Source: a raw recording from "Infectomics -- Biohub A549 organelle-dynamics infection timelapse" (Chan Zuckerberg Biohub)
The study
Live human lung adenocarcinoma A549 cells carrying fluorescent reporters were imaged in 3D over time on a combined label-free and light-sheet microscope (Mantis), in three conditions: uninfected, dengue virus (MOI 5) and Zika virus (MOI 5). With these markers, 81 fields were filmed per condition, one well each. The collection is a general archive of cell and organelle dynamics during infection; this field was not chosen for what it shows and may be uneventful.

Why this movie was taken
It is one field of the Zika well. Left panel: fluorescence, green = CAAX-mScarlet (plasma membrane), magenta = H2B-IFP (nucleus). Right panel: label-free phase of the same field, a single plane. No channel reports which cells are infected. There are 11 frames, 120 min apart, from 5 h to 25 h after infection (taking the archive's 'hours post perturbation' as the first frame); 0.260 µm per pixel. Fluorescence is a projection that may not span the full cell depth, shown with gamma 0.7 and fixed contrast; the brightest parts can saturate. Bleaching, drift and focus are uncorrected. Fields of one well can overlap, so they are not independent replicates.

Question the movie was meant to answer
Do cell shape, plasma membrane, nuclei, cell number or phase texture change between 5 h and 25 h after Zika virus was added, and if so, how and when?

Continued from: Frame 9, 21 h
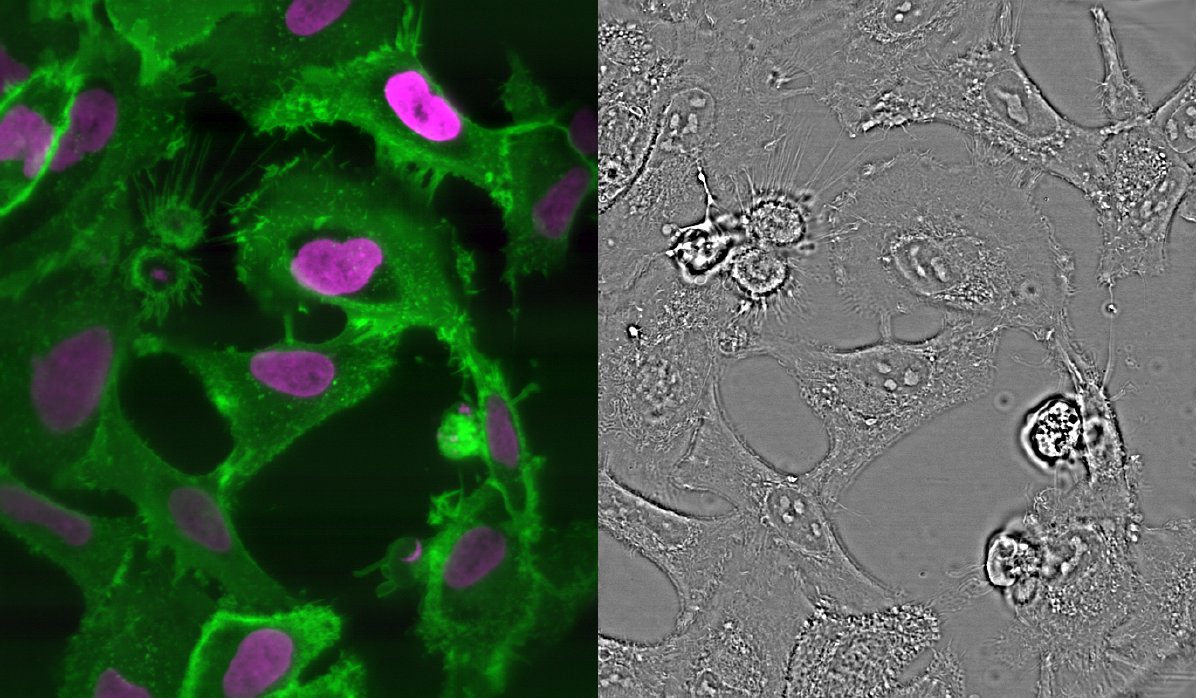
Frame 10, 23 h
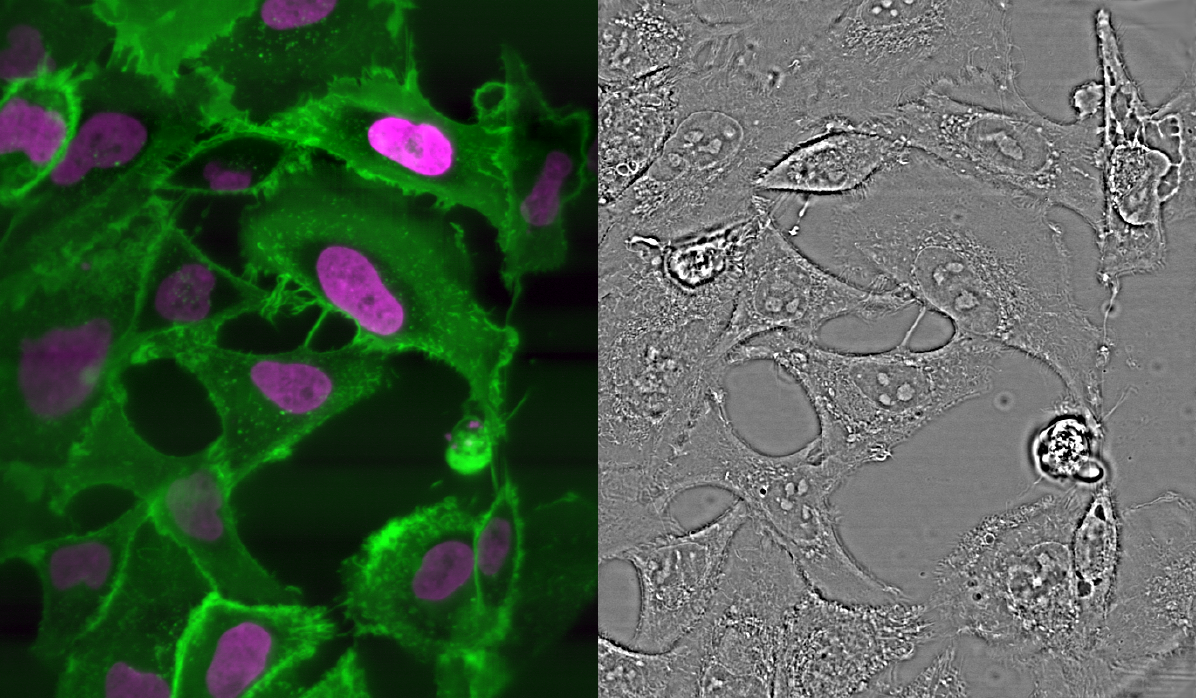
The rounded pair from 21 h has respread into two separate cells, each with a nucleus, so this was a completed division and not apoptosis. The lower daughter is flat, with clear nucleoli, whereas the upper is still a thick, lens-shaped cell stretched toward the strong-H2B cell, so they are readhering at different rates. H2B is readable again in both, which supports projection depth as the cause of its loss during rounding, although their dimness may also reflect sharing the mother's histone pool.

The large central cell's nucleus has lengthened, turned and lost its notch, again favouring mechanical shaping over a fixed viral compartment. The lower of the probable right-hand sisters has slid down beside the dim-nucleus cell, which has spread a ruffled edge where the lower-right corpse lay. That corpse is gone, either detached or engulfed by its neighbour. The upper sister, now near the right edge, shows strong membrane folds and a membrane-bound bleb, with phase-dense granules packed beside its nucleus. These could be early distress, but the granules were already there at 21 h and a likely image seam through the cell distorts its outline. No new death is clear.

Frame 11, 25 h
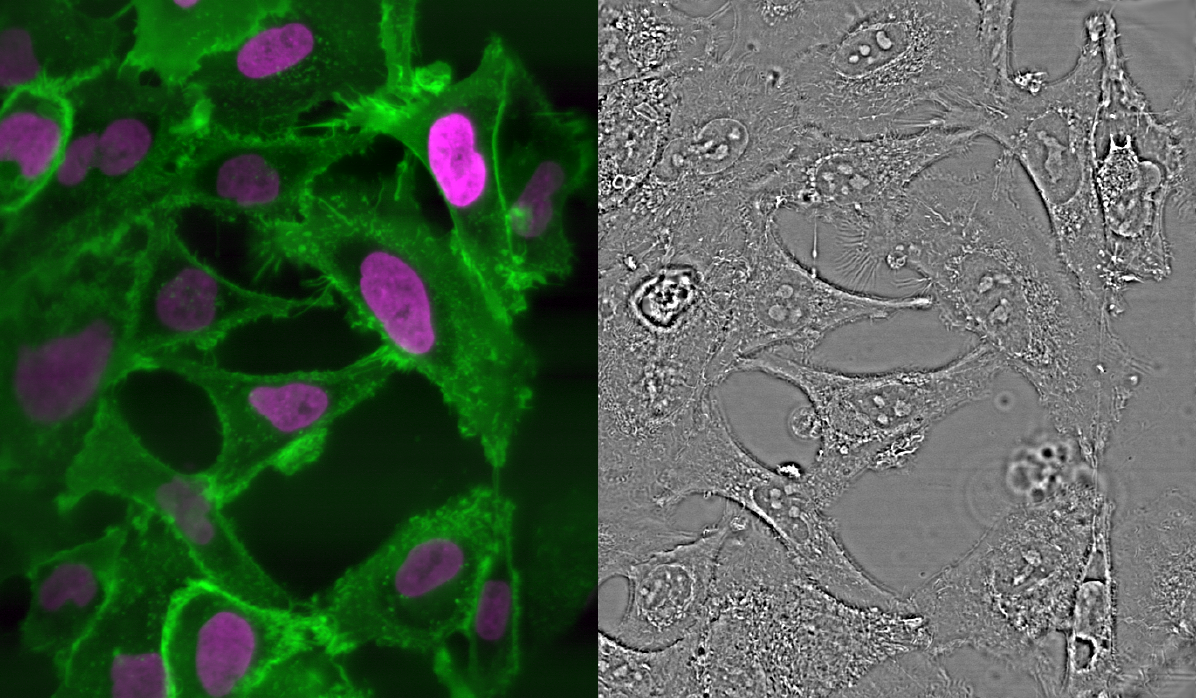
The youngest daughters have completed their recovery from division: the upper one, still lens-shaped at 23 h, is now flat, with a rounded nucleus and clear nucleoli. The two nuclei carry nearly equal H2B, each about half of what the mother's showed at 19 h, so their remaining dimness reflects a shared histone pool.

The large central cell has withdrawn its broad upper lamella, leaving a fan of fine fibres in phase that are probably retraction fibres, while the strong-H2B cell has turned alongside it, its nucleus rotating too. The central corpse has lost its CAAX and H2B signals and appears only as an out-of-focus cluster, probably lifting off. The upper right-hand sister keeps an intact nucleus and has lost its bleb, weakening my distress reading. The lower one is now a narrow spindle with phase-clear pockets at both ends of its nucleus, either vacuoles or spaces under arched membrane. The deeply lobed nucleus at upper left probably belongs to the cell whose nucleus was already constricted at 5 h, so its basic shape is a lasting feature of that cell, not a late viral effect.

By 25 h, this field shows three probable divisions, three probable deaths from 17 h and continuous migration, without a shared shape, nuclear or texture change. Without an infection marker, the deaths cannot be assigned to Zika.

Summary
A549 cells move by extending ruffled, actin-driven fronts and pulling in their tails. They grip the substrate and one another through transient adhesions, and their nuclei deform as they do so. From 5 to 15 h, cells repeatedly met, separated and exchanged neighbours, leaving CAAX-rich retraction fibres. The lower-left cell divided by 11 h, and its daughters were flat at 13 h. A second probable division appeared at 19 h as two dim-nucleus cells joined by a strand, each with well under half the earlier nucleus's H2B. A third appeared at 21 h as a rounded pair that respread by 23–25 h, confirming division over apoptosis.

Death became visible late. Two cells had probably died by 17 h and a third by 19 h. Two of the three left CAAX-dense, blebbed bodies with H2B fragments, fitting apoptosis; the third's mode is less certain. Survivors kept migrating, and gaps between them partly filled. Zika's intracellular steps, known from other work, were not visible here.

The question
The movie answers partly. It clearly shows individual shape, membrane and nuclear changes, but no change shared across the field. CAAX and H2B dim over time, but uninfected fields also dim, so this is not a viral effect. Spread cells with intact nuclei and clear nucleoli are present at both 5 and 25 h. Membrane folds and most nuclear notches come and go, one lobed nucleus was already constricted at 5 h, and phase shows no widespread vacuolation. The clearest late change is death at 17 and 19 h, offset by divisions seen at 11, 19 and 21 h. About 17 nuclei are visible at 5 h and 18 at 25 h, but cells crossing the field edge make this a poor measure of growth.

Three uninfected fields from another well showed no blebbed bodies through 25 h, and their automatically counted nuclei (touching nuclei merged) rose from 12 to 20, 12 to 21 and 6 to 16. Two other Zika fields also contained blebbed, CAAX-dense bodies, and nuclei in the three Zika fields barely changed (15 to 16, 15 to 17, 19 to 18). This makes a Zika effect on survival or net growth more likely, but there is one well per condition, fields may overlap, starting densities differ and no marker shows infection. The deaths are also early: at MOI 1, A549 impedance began to fall at about 24 h (PMC9431523).

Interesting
1. Cells may die with little visible warning. The former central cell was densely folded at 15 h and dead by 17 h, but the lower-right cell looked flat and ordinary two hours before its corpse appeared, and a densely folded cell at the lower edge survived to 25 h. Folding is therefore a poor predictor here. Faster imaging with caspase and infection reporters, in infected and control wells, would find the real first sign.

2. Nuclear notches are often reversible and can hold CAAX-positive vesicles (11 to 15 h). A centrosomal Golgi or endosome cluster, or mechanical strain, could shape them. Reversibility is fairly secure, the cause is not. Golgi, centrosome and dsRNA labels, with actomyosin inhibition, would separate these from viral compartments.

3. Retraction fibres may guide daughters' respreading. Fibres surround both rounded pairs (11 and 21 h), and the daughters later spread apart. In other cells, daughters respread along such fibres into the mother's footprint (PMC7614879); this was not tested here. Faster imaging, laser-cutting of fibres and patterned adhesion could test whether they set spreading direction.

